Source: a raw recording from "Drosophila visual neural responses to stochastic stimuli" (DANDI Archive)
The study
The authors alter ion channel expression in single cell types of the fly motion-detection circuit and ask how the timing of these inputs relates to the speed tuning of motion detection. T4 (light edges) and T5 (dark edges) are direction-selective; T4 receives excitation from Mi1 and Tm3 and inhibition from Mi4 and CT1.

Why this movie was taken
It is one of many recordings across manipulated and control genotypes, made to compare visual responses; it was not chosen for what it shows and may be uneventful. A living female carries RNAi against the calcium channel cacophony in Mi4; two-photon imaging (930 nm) of T4/T5 in the optic lobe with GCaMP6f, brighter when calcium rises. Left: fluorescence, fixed contrast. Right: dF/F against each pixel's 25th percentile in this clip, black -63.9%, white +517.2%. Clip 0 to 59.69 s, 195 frames, 4 raw frames averaged each (about 0.31 s; assumes 13 Hz, though the series header says 3 Hz); raw frames 1-780 of 12762. Stimuli were used, but their content and times are not stored. Scale not recorded; orientation may be rotated or mirrored. Motion-corrected frames can jump or have black margins (204 raw frames moved back); uniform flicker or stripes are probably stray stimulus light. Bleaching not corrected.

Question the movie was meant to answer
Does T4/T5 fluorescence change during the visual session in this genotype, and if so where and when?

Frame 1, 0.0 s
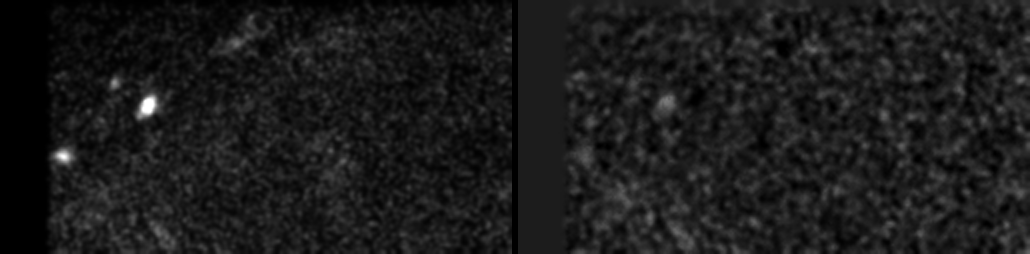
T4 and T5 are the fly's first direction-selective neurons. From other work, T4 dendrites in the medulla compare Mi1 and Tm3 excitation with spatially offset inhibition from Mi4 and CT1, while T5 dendrites do the equivalent for dark edges in the lobula. Both send axons to the lobula plate, sorted into four layers by preferred direction. Cacophony is the main presynaptic calcium channel driving transmitter release in flies, so knocking it down in Mi4 should weaken Mi4's GABA release and remove part of T4's inhibition. T5, which gets little or no direct Mi4 input, should be affected less. GCaMP6f reports the resulting calcium in T4/T5.

At the start, most T4/T5 processes seem to sit at low calcium: GCaMP6f is barely above noise, with only faint patches at the edges of the neuropil, and the close-up of dF/F shows grain without any layer or column. Two compact spots and a weaker neighbour stand out. They could be calcium-rich terminals or somata, strongly expressing cells, or autofluorescent tissue, and brightness alone cannot decide. The brightest is modestly above its own baseline, which hints at activity but could equally be a small shift in position. The layers cannot yet be identified, and no visual response is evident.

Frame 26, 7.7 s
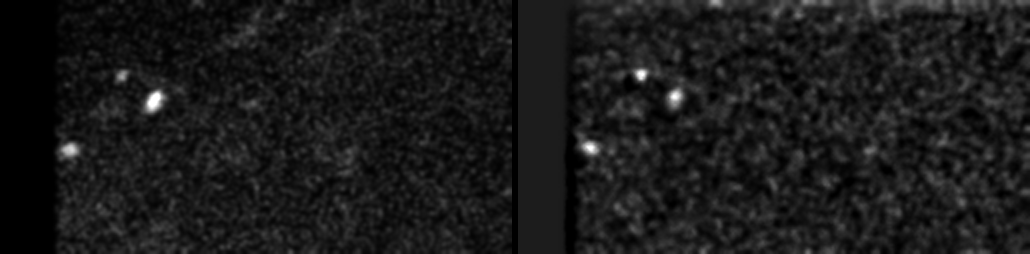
T4 and T5 open with one brief candidate response, then fall quiet. A short oblique neurite or small bundle, far below the three compact sources, is faint in GCaMP6f at 0.0 s, clearly brighter at 0.3 s in raw fluorescence and dF/F, and fading by 1.2 s. It flares while the compact sources are near their usual position and outlasts a single frame, so a calcium rise is likelier than displacement. It may be the end of a reaction to the stimulus or laser starting up, but its beginning lies before the clip.

The compact sources themselves show no convincing calcium response. They shift together while keeping their spacing, and their dF/F flares at 1.2, 5.2 and 7.7 s come when they sit away from their usual position, without a matching rise in raw brightness. This fits brain movement, probably from muscle or gut activity, carrying bright structures over pixels with a dim baseline.

A faint straight strand, possibly a neurite bundle, comes and goes near the neuropil edge, probably as it drifts through the focal plane. If weaker Mi4 inhibition makes T4 more excitable, that has not produced visible ongoing activity here; T4/T5 usually stay quiet without preferred motion.

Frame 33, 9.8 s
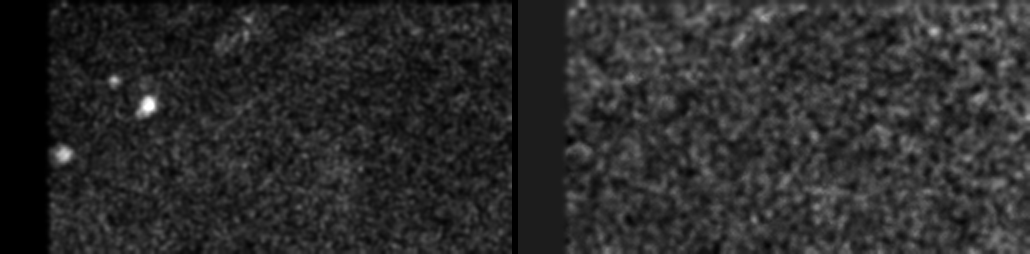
T4 and T5 still give no localized calcium response, and this interval strengthens the movement explanation. The three compact sources stay about as bright in raw GCaMP6f fluorescence, while their dF/F drops at 8.0 s, returns at 8.3 to 9.2 s, and is almost gone by 9.8 s. At 9.2 s all three stretch along the same direction, some with a dark flank where tissue has moved away, and the strand near the neuropil edge flares with them. Separate cells would be unlikely to show such matching shapes through calcium alone, so the brain probably moved and then settled back near its usual position.

A diffuse glow begins at about 8.6 s and climbs smoothly through 9.8 s across almost the whole field, without columns or layers. Motion-driven T4/T5 activity should follow their processes, so stray light from the display is more likely. A rise this gradual would fit a light edge slowly filling the screen better than a sudden flash, and such an edge should drive T4 as it crosses the receptive fields of the imaged cells. None has visibly responded yet. An effect of losing cacophony in Mi4 remains untested here.

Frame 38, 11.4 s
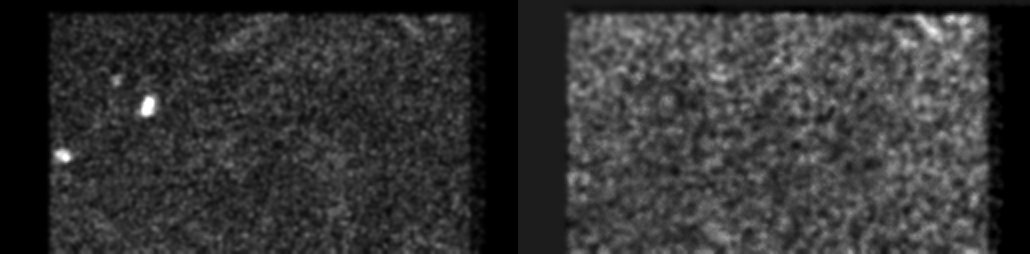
T4 and T5 show their first candidate response to the brightening display. At 11.1 s a patch near the neuropil edge, far from the compact sources, rises above its baseline; by 11.4 s it looks like a short oblique strand, faintly visible in raw GCaMP6f too. Its shape suggests a neurite or small bundle. The tissue is already brighter there at 11.1 s, before the large correction shift that leaves empty margins at 11.4 s, so that shift did not create it. Brain movement or focus drift could still contribute, and a real response should recur at the same place when the stimulus returns to it.

The compact sources regain dark-flanked dF/F at 10.2 to 10.8 s, then lose it by 11.4 s while staying bright in raw fluorescence, as displacement predicts.

The diffuse glow keeps climbing without layers or columns, so stray light remains its likely source. If it tracks a light edge filling the screen, the edge is still moving now, and T4 cells would be expected to respond in turn as it reaches the part of the world each one views. That is the likelier cell type here, although the movie does not identify it.

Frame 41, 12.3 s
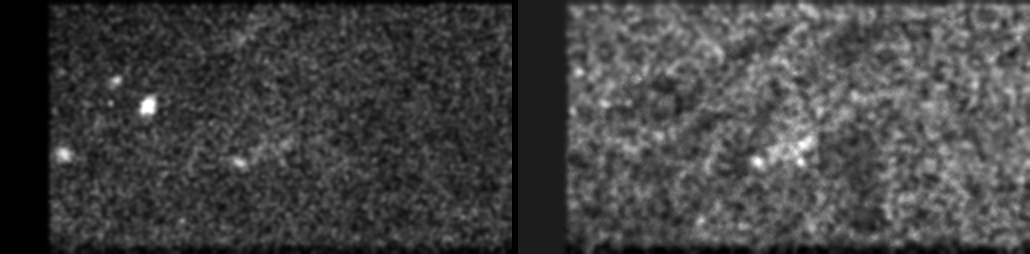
T4 and T5 now carry a calcium signal that travels across the tissue. GCaMP6f rises in a patch near the neuropil edge at 11.7 s, then in a broader patch at 12.0 s that lies deeper, meaning farther from that edge within the single imaged plane. By 12.3 s the earlier patches have faded, and a compact spot with a short band beside it brightens deeper still, in raw fluorescence as well as dF/F. The three compact sources stay in register and show no dark-flanked dF/F at 12.3 s, so sideways displacement explains this poorly.

T4/T5 processes are retinotopic, so a moving edge would probably activate neighbouring cells in turn. The strand at 11.4 s fits as an early part of the same sequence. The diffuse glow is still climbing throughout, as expected while a light edge advances over the display, which makes T4 the likelier responder. However, the correction shifts are large until 12.0 s, so tilt or focus drift could add to the apparent travel. A repeat would settle this; one event says nothing about Mi4.

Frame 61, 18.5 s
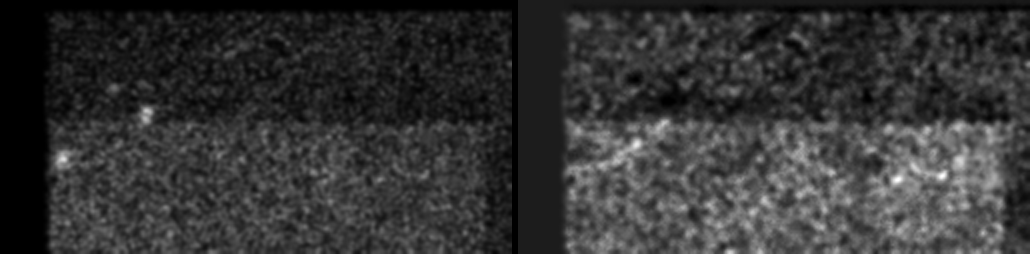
T4 and T5 reach the peak of this travelling response at 12.6 to 12.9 s. The compact spot brightens strongly, a second small process nearer the compact sources joins it, and GCaMP6f spreads into a broad patch on the spot's deeper side by 13.2 s. The brain shifts at 12.9 s and gives the compact sources dark flanks, but the spots were already bright before that shift and remain bright after it, so calcium entry is the better reading. The broad patch is gone by about 14 s. The main spot falls to half in about 0.8 s and is hard to see by 16 s, so its calcium or indicator clears slowly.

The diffuse glow stops climbing at about 13.2 s and then stays level. The tissue is otherwise quiet through 17.5 s, apart from dark-flanked dF/F as the brain shifts. T4/T5 thus respond while the light is changing and not to steady light, as expected of cells driven by a moving edge.

At 18.5 s a straight step crosses the tissue. The two upper compact sources dim by about the same factor as their surroundings while the lowest, across the step, does not. Lost light would leave the sources' own signal intact, so this is probably missing image area after motion correction and carries no neural meaning.

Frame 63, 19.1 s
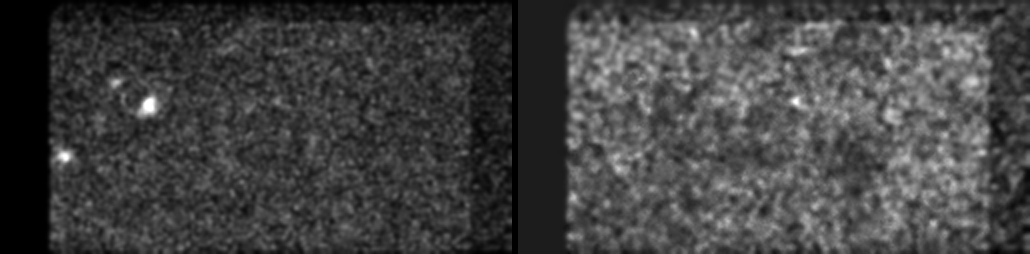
T4 and T5 give no sustained calcium response here, which suits a display that is lit but steady: the diffuse glow is back at its plateau by 19.1 s. The upper compact sources regain raw GCaMP6f brightness by 18.8 s and more by 19.1 s, yet none flares in dF/F. Their recovery keeps pace with the surrounding tissue as the straight step weakens at 18.8 s and vanishes by 19.1 s, so it reflects restored image area rather than calcium or a return to focus.

No neural process would respect that boundary, and stray light cannot explain it either, because light added from outside would not scale the sources up and down with the background. The even glow itself, without columns or layers, is still best read as stimulus light.

One distant spot appears at 18.8 s and fades by 19.1 s, when another, with a short band along the edge strand, brightens elsewhere. These might be brief terminal signals, but single frames taken while parts of the image are missing cannot separate calcium from displacement or noise. They do not amount to a repeat of the 12 to 13 s response, nor do they test Mi4's role.

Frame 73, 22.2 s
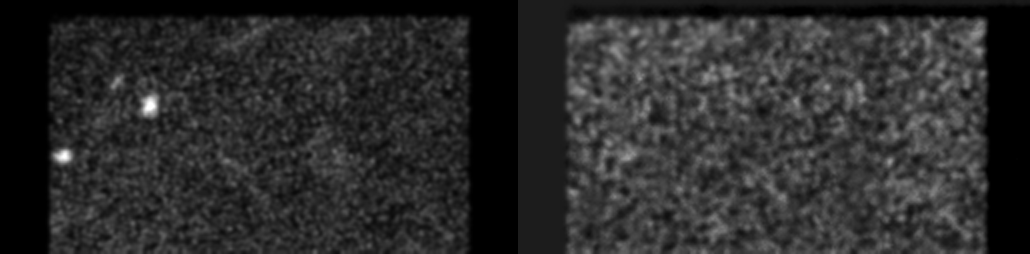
T4 and T5 mostly stay quiet in this interval, while the display appears to start darkening. The even dF/F glow persists through 20.6 s, weakens from about 21 s and has lost nearly half of its rise by 22.2 s, while the compact sources stay bright in raw fluorescence. A loss this even, without layers or columns, would be unusual for calcium clearing from separate T4/T5 processes. A gradual fall would fit a dark edge beginning to sweep the screen, which should favour T5 rather than T4, but no process has clearly answered it yet.

The distant spot at 19.1 s is gone by 19.7 s, but the band along the edge strand is still faintly visible then, so it is less likely to be noise; a small shift of that resting strand could account for it. It fades afterward, and a small patch nearby at 21.2 s is too weak to count as a response.

At 22.2 s, faint oblique strands show in raw fluorescence with little matching dF/F. They are probably neurites holding resting GCaMP6f, easier to see against the darker background. Movement continues, and no Mi4 effect can be read.

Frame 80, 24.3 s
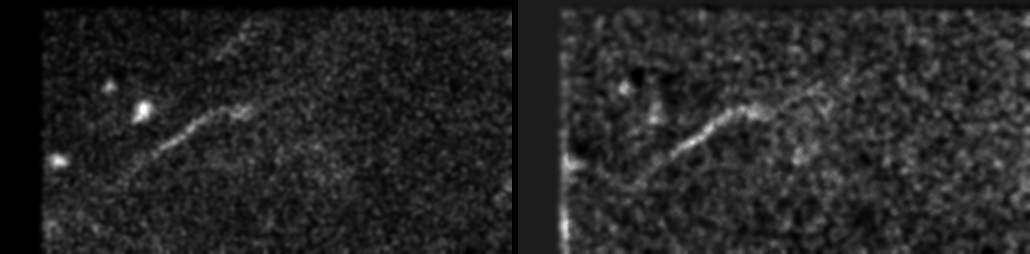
T4 and T5 now reveal a long, bent neurite or thin bundle while the display is darkening. It is absent through 23.7 s, faint and straight at 24.0 s, and by 24.3 s bright along much of its length in both raw GCaMP6f fluorescence and dF/F. It leaves no clear dark trace beside it, so a simple sideways slide is unlikely. The diffuse glow has been falling since about 21 s and is still falling, as it would while a dark edge crosses the screen, so a calcium rise in T5 as the edge reaches its receptive field is a good explanation.

Tissue entering the focal plane remains possible, because the upper compact sources regain dark-flanked dF/F at 24.0 to 24.3 s, showing that the brain is moving again. How the neurite fades as the brain settles, and whether it lights up again, should help separate the two.

A second strand, nearer the neuropil edge, stays faint in raw fluorescence from 22.8 s with little dF/F, consistent with resting GCaMP6f. Nothing here isolates an effect of Mi4.

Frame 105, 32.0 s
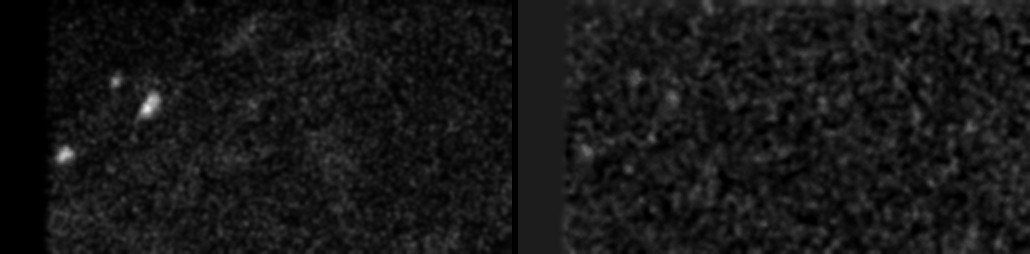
T4 and T5 pass the signal on as the display finishes darkening. The bent neurite is still visible but weaker at 24.6 s, with GCaMP6f raised just beyond it, and is gone by 24.9 s. At 25.5 s two neighbouring patches brighten much deeper, and they are gone by 26.8 s. One of these patches overlaps the broad patch seen at 13.2 to 13.5 s, so this site has now responded once as the light rose and once as it fell. Terminals of T4 and T5 lie together in the lobula plate layer for their shared preferred direction, so a light edge and then a dark edge moving the same way could produce this. The order, from the neuropil edge inward, also matches the 11 to 13 s sequence.

Loss within about 1.2 s fits calcium clearance. The compact sources and the edge strand remain visible throughout, which argues against a large focus change.

From about 27 to 32.0 s the glow sits at its floor and the T4/T5 processes are quiet. Darkness without motion gives them little drive, and if Mi4's loss of cacophony makes T4 more excitable, no sustained activity reveals it here.

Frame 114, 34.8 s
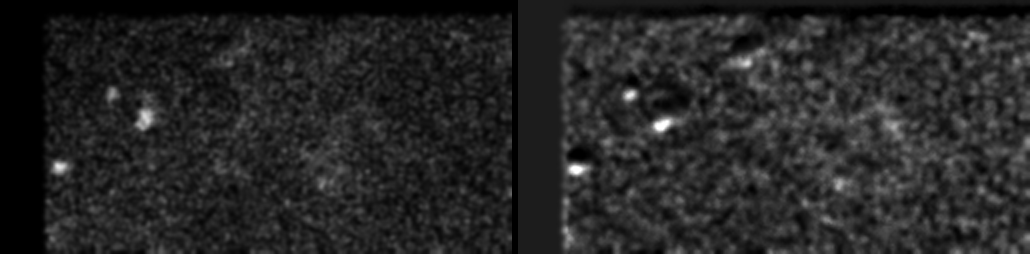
T4 and T5 respond again as the display brightens a second time. Between 33.2 and 33.8 s, GCaMP6f rises deep in the tissue in a bright core with fainter arms, and in two smaller patches toward the compact sources, in raw fluorescence and dF/F alike; the core peaks at 34.2 s. The two smaller patches sit where the two spots lit up at 12.6 to 12.9 s, so the same processes have answered both brightenings. That recurrence, together with compact sources that barely shift and show no dark flanks at the onset, makes calcium entry the clear favourite over displacement. T4, which responds to light edges, is the likelier cell type.

The diffuse glow starts to climb from its floor at about 33 s, together with the local rise, so both probably come from the same moving light edge. The core now brightens far more than it did in the first brightening and the smaller patches less, as expected if the edge travels in a different direction.

By 34.5 s the arms have mostly faded, leaving the core and a thin strand; by 34.8 s only weak traces remain. This fits calcium clearance within about a second, although the brain moves during the decline. Without control flies, Mi4's contribution remains unknown.

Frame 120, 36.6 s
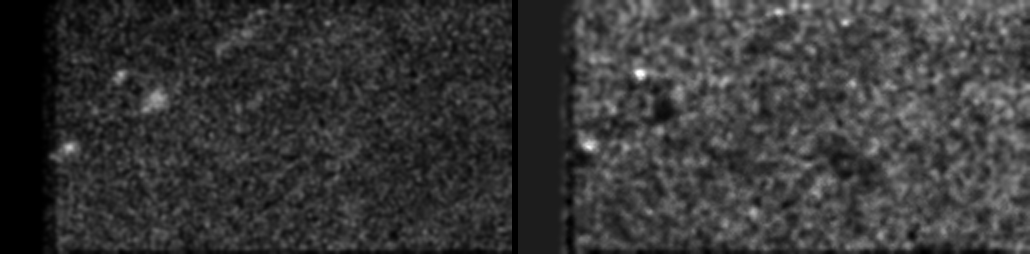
T4 and T5 fall quiet after the 33 to 34 s rise. A faint oblique strand just beyond the core, on the side toward the neuropil edge, still stands out in dF/F at 35.1 s, beside a weak raw haze; both are hard to detect by 35.7 s. Because the brain is displaced at 34.8 to 35.1 s and settles as they fade, calcium clearance and displacement cannot be separated for this tail. The compact sources and edge strand lose their dark-flanked dF/F between 35.1 and 35.7 s, while the two brightest sources stay bright in raw GCaMP6f, marking a return to their usual position.

The diffuse glow keeps climbing without layers or columns, as it would while a light edge goes on filling the screen; the imaged cells have probably already been passed by it. By 36.6 s a deep area, near the earlier haze, stays darker in dF/F; brighter resting GCaMP6f there could make added light a smaller fraction, though displacement is also possible.

At 36.6 s the brain moves again: all three sources shift together, and the largest dims and spreads, suggesting a focus change. No new T4/T5 response is evident, and Mi4's role remains untested.

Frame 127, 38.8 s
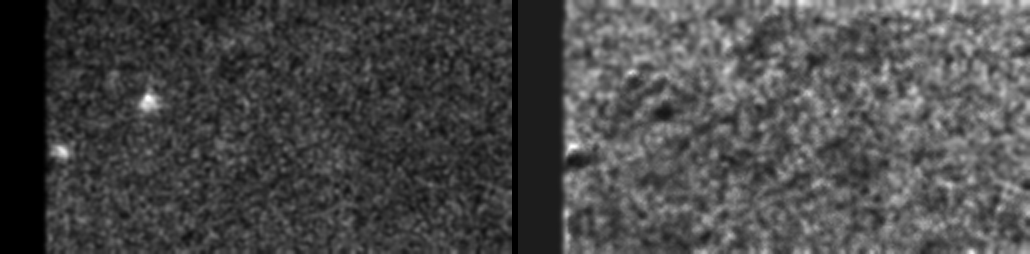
T4 and T5 show no localized calcium response here; added stimulus light still best explains the diffuse glow, which persists through 38.8 s without layers or columns. The largest compact source supports this: it regains its compact shape and raw GCaMP6f brightness by 37.2 s, yet often looks darker than its surroundings in dF/F. Stray light adds a smaller fraction to tissue that is already bright, whereas a shared calcium rise would not predict that pattern. The deep area near the earlier response also stays faintly darker after the movement at 36.6 s, so resting GCaMP6f now seems likelier there than brief displacement.

The smallest source weakens and is barely visible by 38.8 s, when the edge strand is also hard to see, while the other two sources stay bright. Because the lowest source regains a dark flank then, the brain has probably shifted or tilted, though a calcium fall in the smallest source is not excluded. Any Mi4 effect remains untested.

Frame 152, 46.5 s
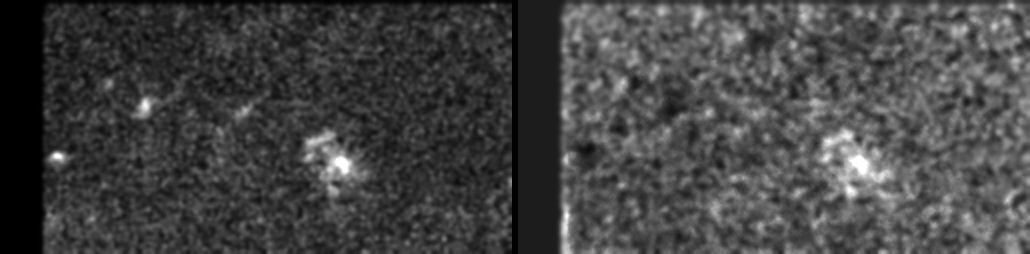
T4 and T5 stay quiet on the lit plateau until 45.2 s, then respond in sequence. At 45.5 s GCaMP6f flares in a compact patch at the part of the tissue farthest from the neuropil edge, peaks at 45.8 s and dims by 46.2 s. At 46.5 s the signal has moved toward the edge, to a bright core with fainter arms overlapping the site of the branched signal at 33 to 34 s. All of this is present in raw fluorescence and dF/F alike. The compact sources keep their spacing without dark-flanked flares during the sequence, which argues against sideways movement.

This order runs opposite to the one at 11 to 13 s and 24 to 25 s, which began near the edge and moved inward. An image crossing the eye the other way would do that to retinotopic processes. The diffuse glow is just beginning to ease from its plateau, so a dark edge has probably started across the screen, making T5 the likelier responder. Stray light falls as these processes brighten and cannot explain them.

The smallest source is faintly visible again from 41.2 s, so its weakening at 38.8 s was temporary. Short strands near the largest source show in raw fluorescence with little dF/F, probably resting signal. Mi4's contribution still needs controls.

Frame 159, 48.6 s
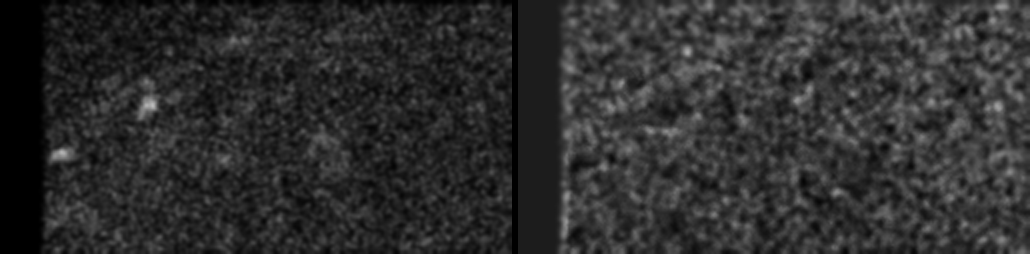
T4 and T5 now give the clearest calcium transient of the clip. By 46.8 s GCaMP6f joins the deep core and its arms into one bright patch, while a separate short neurite toward the largest compact source flares, continuing the advance toward the neuropil edge. That neurite lies on the path of the bent process that lit up at 24.3 s, so the same place has answered both darkenings of the display. This supports T5 cells driven by a dark edge, and makes a chance shift of focus unlikely in either case.

The core falls below half of its peak by 47.1 s and to about a fifth by 47.4 s, before the large brain movement at 48.0 s, so calcium clearance explains the decay. A raw haze without dF/F remains at the core's site at 48.6 s, supporting resting GCaMP6f there. The compact sources dim slightly at 46.8 s, so a small focus change may have added to the peak.

At 48.0 s dark-flanked sources and a long straight strand mark displacement; the strand lingers weakly at 48.3 s, then is lost. The diffuse glow has been falling since about 46 s and is near half of its plateau by 48.6 s. A visual drive is therefore likely, and Mi4's effect is untested.

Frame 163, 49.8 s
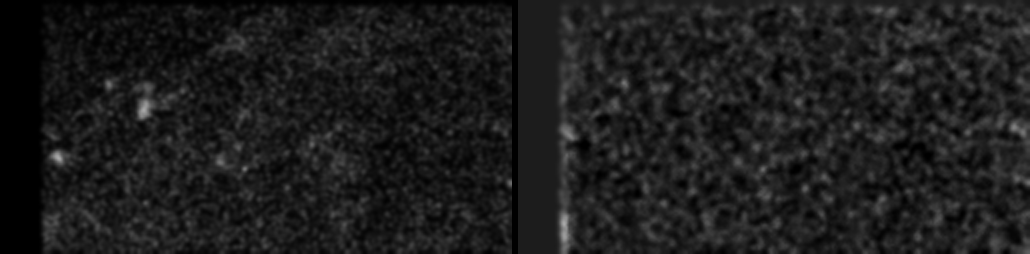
T4 and T5 return to quiet after the 46.8 s transient, with no new response in the deep core or its arms. A weak raw GCaMP6f haze remains at that site through 49.8 s without matching dF/F, which again fits resting indicator in processes still near focus. Those neurites therefore seem to be present but inactive, rather than lost from view.

The diffuse glow declines smoothly and nears its floor by 49.8 s, without layers or columns, as it would when a dark edge finishes covering the screen. The imaged processes answered only the early part of this fall, so the edge probably left their receptive fields before it left the display. The smallest compact source, hard to see at 48.6 to 48.9 s, is visible again by 49.5 s while the other two keep their places, probably as the brain settles back into focus.

One spot at the far limit of the imaged tissue flares at 49.2 s in raw fluorescence and dF/F, then nearly vanishes. A faint spot has shown at that border before when the brain shifted, so a resting structure moving into view is likelier than a brief calcium rise in a terminal. Nothing here tests Mi4.

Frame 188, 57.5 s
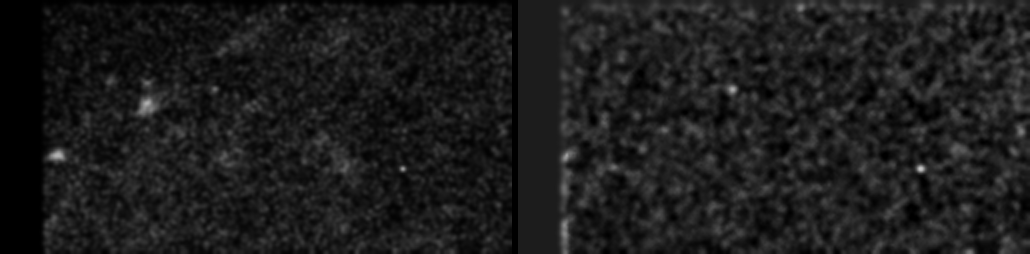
T4 and T5 stay quiet through most of this interval, with no recurrence of the branched deep response. A weak raw GCaMP6f haze persists deep in the tissue with little dF/F, so those processes probably remain near focus at resting calcium. The diffuse glow sits at its floor from about 51 to 56.5 s, as in the quiet period near 27 to 32 s, so the display is probably dark and still. Direction-selective cells need a moving edge, and their silence here is what an absent stimulus predicts.

The lowest compact source is raised in dF/F at 51.1 and 53.5 s, but at 51.1 s the largest source also brightens in raw fluorescence, which suggests a shared focus change. The upper sources gain dark-flanked dF/F at 55.1 s and lose it by 56.3 s, marking another brief displacement.

At 57.5 s two isolated points appear far apart, in raw fluorescence and dF/F. They could be small active terminals, but their tiny size and single appearance fit noise equally well. The diffuse glow has begun to climb again since about 57 s, probably the start of another light edge. Mi4's effect remains untested.

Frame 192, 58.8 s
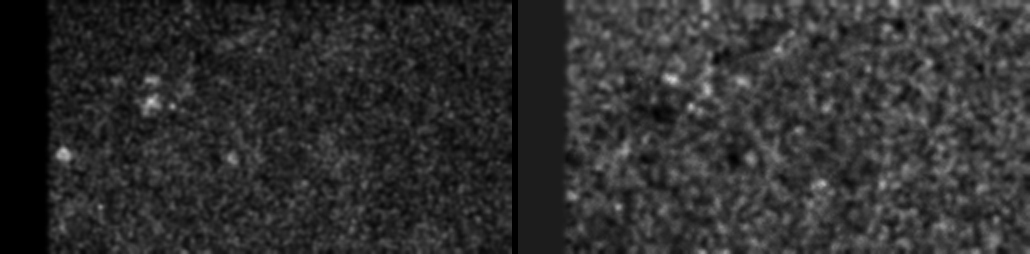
T4 and T5 show no convincing calcium response here. The two isolated points from 57.5 s are gone by 57.8 s, leaving no decaying tail or neighbouring signal. GCaMP6f normally dims over a few hundred milliseconds, so such abrupt loss now favours noise over active terminals, although one very brief signal cannot be excluded.

The diffuse glow strengthens from 58.2 to 58.8 s across the tissue, without layers or columns, again as added stimulus light would. No deep branched response has followed it by 58.8 s.

The brain shifts by 58.5 s, and at 58.8 s the smaller upper source separates clearly from the largest. Dark-flanked dF/F then appears at the largest source, along the edge strand and beside a small deep spot that is also visible in raw fluorescence. That shared pattern suggests bright resting structures were displaced or refocused, so the nearby dF/F spots are poor evidence for calcium entry. Mi4's effect remains untested.

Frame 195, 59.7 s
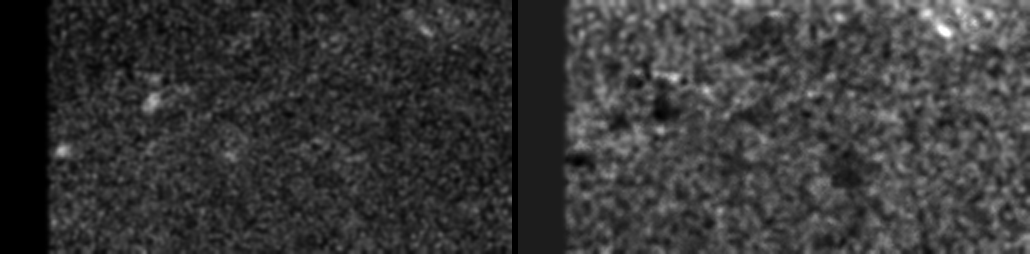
T4 and T5 end the clip with a response that repeats an earlier one. Absent at 59.4 s, a short oblique neurite or terminal near the neuropil edge flares at 59.7 s in raw GCaMP6f fluorescence and dF/F, with weaker spots beside it. Allowing for brain shift, it lies where the strand lit up at 11.1 to 11.4 s, and the diffuse glow has climbed to the same level as it had then. The same process thus answers at the same stage of the brightening, as expected if a light edge has again reached the part of the world it views. The brain shifts at this moment and the compact sources regain dark flanks, so focus may contribute, and the decay is not recorded.

The glow continues to climb, while the compact sources and a deep area look darker in dF/F, as stray light over bright resting tissue predicts. A strand beside the largest source, clear in raw fluorescence at 59.4 s with little dF/F, is probably a resting neurite.

Over the minute, the stronger T4/T5 rises fall as the display light is changing or has just finished changing, most clearly deep at 45.5 to 47.4 s, and the direction in which they spread reverses between the first and second cycles. Mi4's effect still needs control flies.

